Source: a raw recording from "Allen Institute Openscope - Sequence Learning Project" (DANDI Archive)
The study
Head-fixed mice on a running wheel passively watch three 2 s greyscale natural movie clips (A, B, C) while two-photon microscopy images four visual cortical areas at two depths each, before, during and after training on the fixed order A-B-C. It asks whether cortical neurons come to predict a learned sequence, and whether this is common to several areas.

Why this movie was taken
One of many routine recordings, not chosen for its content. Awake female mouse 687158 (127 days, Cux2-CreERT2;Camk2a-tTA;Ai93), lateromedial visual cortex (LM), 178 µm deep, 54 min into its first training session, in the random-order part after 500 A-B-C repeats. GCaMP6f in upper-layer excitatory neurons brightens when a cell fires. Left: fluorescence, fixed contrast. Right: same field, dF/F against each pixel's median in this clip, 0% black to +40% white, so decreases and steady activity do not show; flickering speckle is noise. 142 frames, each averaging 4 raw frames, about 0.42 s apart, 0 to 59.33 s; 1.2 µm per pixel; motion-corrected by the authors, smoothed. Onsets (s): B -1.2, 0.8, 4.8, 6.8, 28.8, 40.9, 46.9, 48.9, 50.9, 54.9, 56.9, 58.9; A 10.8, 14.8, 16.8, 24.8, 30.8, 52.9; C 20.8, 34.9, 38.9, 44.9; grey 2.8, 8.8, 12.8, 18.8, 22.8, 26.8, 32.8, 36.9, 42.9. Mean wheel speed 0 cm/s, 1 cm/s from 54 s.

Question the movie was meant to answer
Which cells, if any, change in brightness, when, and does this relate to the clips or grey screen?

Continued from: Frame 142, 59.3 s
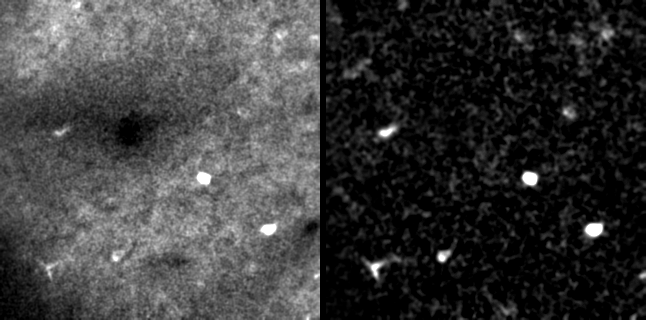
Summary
Layer 2/3 excitatory neurons in LM fire sparsely. Spikes admit calcium, GCaMP6f brightens, and most cells fade within one to three frames, mainly through calcium clearance. Against this changing background, a few cells keep time with the clips from start to end. A soma below and to the right of the vessel rose as B ended at 0.8 s and saturated at 2.9, 6.7, 8.8, 30.7, 48.8, 50.5, 52.6–53.0, 56.8 and 58.9 s, missing only the B that ended at 42.9 s. A lower-right neuron and one beside the small lower vessel joined in about half of these B clips or more, from 2.9 s on. A lower-left soma rose 1.2–1.4 s into all six A clips (12.2, 16.0, 18.1, 26.1, 32.0 and 54.3 s), at 18–45%.

Other groups fired only once or irregularly, such as early in A (25.2 s) and in mid-C (36.2 s). Grey was usually quieter (24.4, 32.8, 44.2 s) but not silent (23.6, 28.2 s).

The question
The movie answers this largely. The late-B cell fired in ten of the eleven B clips that ended, starting about 1.6–1.9 s after onset, and at that phase in none of the other 19 clips or grey screens. B, grey or A followed, and the rise often preceded the switch (50.5, 58.5 s), so surprise at what follows cannot start it. The lower-left cell was as selective for A. A low-lying cell rose late in C, clearly at 40.8 and 46.7 s but weakly at 22.3 and 36.6 s, so a C response is only suggested. No cell marked grey reliably. In a fixed-order recording of this mouse four days later, cells at matching positions again fired around every B-to-C switch and 1.0–1.5 s into every A. This supports stable clip-linked firing; image tuning and learned anticipation of C remain inseparable.

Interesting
Timing was far steadier than strength: the late-B cell skipped one B completely (42.9 s), and the late-A cell varied more than twofold. In V1, movie responses are likewise fixed in time but variable in gain across weeks (PMC8397750). I am confident of the timing, less of the cause. Both partners already fired strongly at 6.7 s and were brightest at 56.8 and 58.9 s, after slow walking began at 54 s, so arousal may have raised gain. Test: many random B clips, with unclipped traces, pupil size and running.

Processes beside active somata glowed at 56.8 and 58.9 s. Back-propagating spikes probably loaded dendrites with calcium, which could support plasticity. I am moderately sure, since focus may vary as the mouse walks. Test: image soma and dendrites in several planes at higher speed.

The diffuse signal was about 3% higher during clips than in grey on average, so it probably includes visually driven neuropil input, but it wandered: up in grey (37.9 s), down within C (35.8 s) and low through the B clips of 48.9–52.9 s. Arousal may add to it. Test: regress neuropil against clip, pupil and depth, using a calcium-independent red marker.

